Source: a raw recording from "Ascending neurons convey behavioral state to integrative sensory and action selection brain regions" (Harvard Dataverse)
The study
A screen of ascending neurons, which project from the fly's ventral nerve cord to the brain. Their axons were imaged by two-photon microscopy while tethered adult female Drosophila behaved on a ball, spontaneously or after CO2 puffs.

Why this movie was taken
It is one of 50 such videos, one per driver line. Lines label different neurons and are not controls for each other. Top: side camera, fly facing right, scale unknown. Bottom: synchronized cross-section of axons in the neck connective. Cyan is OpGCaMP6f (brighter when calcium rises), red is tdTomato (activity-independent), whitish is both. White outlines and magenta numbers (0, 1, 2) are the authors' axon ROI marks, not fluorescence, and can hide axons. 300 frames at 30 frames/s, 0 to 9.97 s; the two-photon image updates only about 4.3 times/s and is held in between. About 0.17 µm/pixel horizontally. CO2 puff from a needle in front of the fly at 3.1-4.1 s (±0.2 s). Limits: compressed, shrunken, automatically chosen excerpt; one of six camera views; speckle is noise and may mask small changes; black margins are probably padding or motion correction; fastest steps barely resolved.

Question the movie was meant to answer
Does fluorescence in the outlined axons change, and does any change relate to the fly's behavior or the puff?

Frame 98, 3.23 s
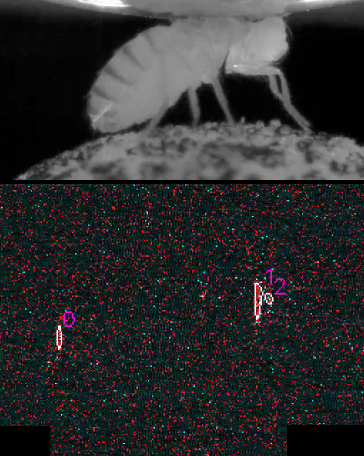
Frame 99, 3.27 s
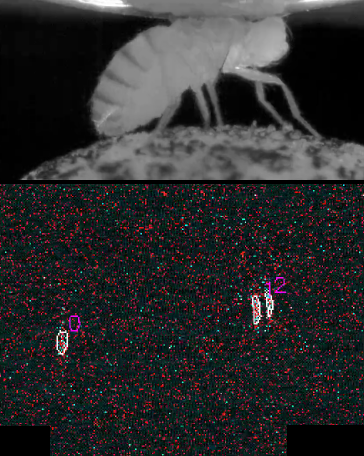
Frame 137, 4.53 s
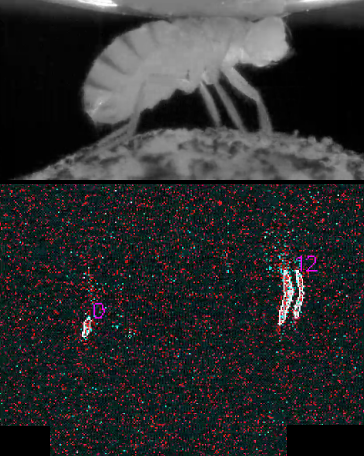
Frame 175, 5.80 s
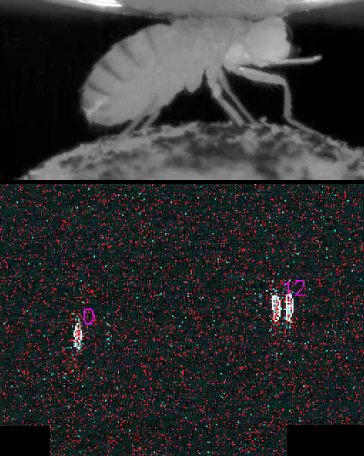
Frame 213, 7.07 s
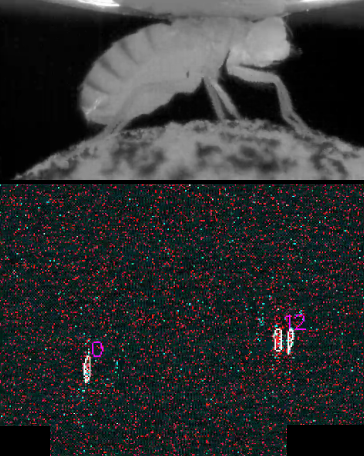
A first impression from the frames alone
Sideways position of the connective may follow forward walking and return during pauses, reaches and retreats. Seen: during the first retreat (3.27-3.97 s) the axons stay close to their standing lateral position. They sit several micrometres to one side in most images from forward bursts (4.53, 4.83, 5.67, 7.07, 7.67, 7.97, 8.80, 9.37 s). They lie back near the standing position at 5.40 s (between bursts), 5.97 and 7.40 s (foreleg held out), 8.24 s (ball jerks backward) and 9.10 s (easing backward). This looks like switching between two positions rather than drift. Inference: forward drive may change neck or prothoracic muscle tension, or an asymmetric posture may pull the cord. If so, tdTomato position is an unplanned readout of locomotor state. Exceptions are 8.54 s (forward, little shift), 6.54 s (shifted with a foreleg out) and 9.97 s (near-stop, partly shifted). I noticed the pattern after the fact in few images.

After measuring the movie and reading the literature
Neck nerve may slide sideways as flies turn
In tethered walking flies the nerve bundle in the neck moves sideways by a few micrometres, and in the four movies that could be tested this movement tended to go with turning or side-stepping on the ball, clearly so in two of them and only weakly in the other two.

First, what is missing. The decisive test, raw tdTomato position against the authors' ball sensors over full recordings, cannot be run here, and no test addresses the cause. Taken alone, this movie does not establish the yaw link once lag is searched (4 of 24 circular shifts as large).

What is seen: after the puff all three labelled axons move sideways. Standing jitter is about 1 pixel, moving SD about 11 pixels, range about 7 µm, and axons on both sides move together (r=0.86). Positions form a continuum, not two states, and change between successive images (autocorrelation -0.19).

The reader linked this to forward walking. Side-view ball speed does correlate weakly with position in four of four movies (r 0.33-0.53), but turning also moves the near face of the ball horizontally. I fitted three ball rotations; synthetic spheres were recovered with modest leakage. Position then follows yaw with the same sign in four of four testable flies (mean r=-0.45, 0 of 2,000 shuffles with lag searched) and roll equally (-0.43), while forward gives 0.18 (p=0.27). The yaw result survives omitting any movie, omitting the largest turns, ranks, and assumed camera tilts of up to 30 degrees.

What counts against it: only two of four movies are significant alone for yaw; yaw predicts left-out images poorly in two (R2 0.11 and 0.03); rotation explains 15-43% of variance; in SS46233 the axons move nearly as much with the ball still; and of the reader's images, 8.54 s turns without shift, 9.97 s is shifted with the ball nearly still, and 5.67 s is shifted with forward rotation but little yaw. The dismissal of forward walking is weaker than the support for turning: a camera looking down by 10 degrees would make forward significant too. The data suggest tilt near zero (estimates -2.5 to 6.5 degrees, intervals up to 14).

Step phase, undersampled at 4.3 images/s, remains open. Leg pose from one side does not predict lateral position in any of four movies, but its control, vertical position, beats all shifts only in the main one.

So the shift is real, and turning or side-stepping is its better-supported correlate in these four flies. An asymmetric posture pulling the cord is inference. The nearest paper opened, PMC9411199, already reports large translations of the connective and corrects them; the source also treats movement as artefact. New is only the link to signed turning. It matters as a caution, since the paper relates left-right fluorescence differences to yaw and roll; whether movement affects those signals was not tested.

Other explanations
1. Forward drive. For: side-view ball speed gives r 0.33-0.53, same sign, in 4 of 4 movies; partial r given yaw is 0.16-0.30, positive in 4 of 4; with an assumed 10-20 degree downward camera tilt forward matches yaw (0.34-0.44). Against: at no tilt, mean r 0.18, p 0.27 and 0 of 4 significant alone; forward and yaw estimates imply tilts of 1.6, -2.5, 2.7 and 6.5 degrees, though intervals reach 14 and this assumes forward and turning are unrelated; the stage underside seems visible, suggesting the camera does not look down (inference). About 15% as main cause; a smaller share is quite possible.
2. Step phase sampled too slowly. For: position flips between images and limb signals have power at about 2-3 Hz against 4.3 images/s. Against: leg-pose components do not beat circular shifts for lateral position in 0 of 4 movies, before or after removing yaw. But this is weak evidence: the same method predicts vertical position beyond all shifts only in the main movie (0 of 24; others 4/32, 3/36, 8/20), and a one-sided camera sees left-right phase poorly. About 40% that it explains much of the residual. Turning within strides would look alike.
3. ROI or registration error. Against: axons on both sides agree, standing jitter about 1 px. About 3% for the main movie; SS46233 tracking is less sure.
4. Slow drift. Against: main autocorrelation -0.19; fast yaw alone still works. For: SS41806 changes slowly (0.73). About 3%.
5. Forward rotation leaking into the yaw fit. For: synthetic 10 px pitch gives -3 px yaw. Against: forward and yaw nearly uncorrelated (-0.08 to 0.08); in the 11 frames with usable rows nearer rows move faster, as with turning. About 10%.

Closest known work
Nearest: PMC9411199 (opened, passages only): connective recordings 'suffer from large inter-frame motion including large translations', x being medial-lateral, corrected by centre of mass and optic flow. Same movement and preparation type; it is not related to the direction of behaviour.
PMC6197219 (opened, passages): VNC moves and deforms in behaviour; vertical artefacts accompany walking; thorax, head and abdomen glued. No lateral or turn-linked movement in passages read.
PMC9605690 (opened, passages): same imaging, motion corrected; turning related to descending-neuron activity, not position.
PMC10076225 (source, opened, passages): displacement as nuisance; turn-related fluorescence differences.
Left as new: only the association of signed lateral position with yaw/roll, in four flies. Searches gave nothing closer, but reach only openly licensed papers.

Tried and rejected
Forward velocity at seven smoothings and speed at two, over lags: modest at best. Slow walking state: nothing. Leg, head/neck and abdomen pose for lateral position: chance. Two-state switching: values continuous. Side-view ball speed across movies at first seemed to support the forward reading; separating rotations changed that, but the separation depends on camera tilt. Negative lag not interpreted: display offset unknown.

Data processing: projection or averaging is not involved (single scanned sections). Two-photon images are held about 7 frames, so only unique images were counted. Row-by-row scanning distorts shape within an image, and 4.3 images/s aliases faster movement. The 10-s window was picked automatically from fluorescence traces, so turns may be over-represented. Compression and downscaling are unlikely to give 7 µm shifts. Outlines are author-drawn; label and image tracks agree at r=0.96, but only 0.61 in SS41806.

NOT RUN, not possible here: authors' ball sensors, all cameras, full-length raw tdTomato, any test of cause.

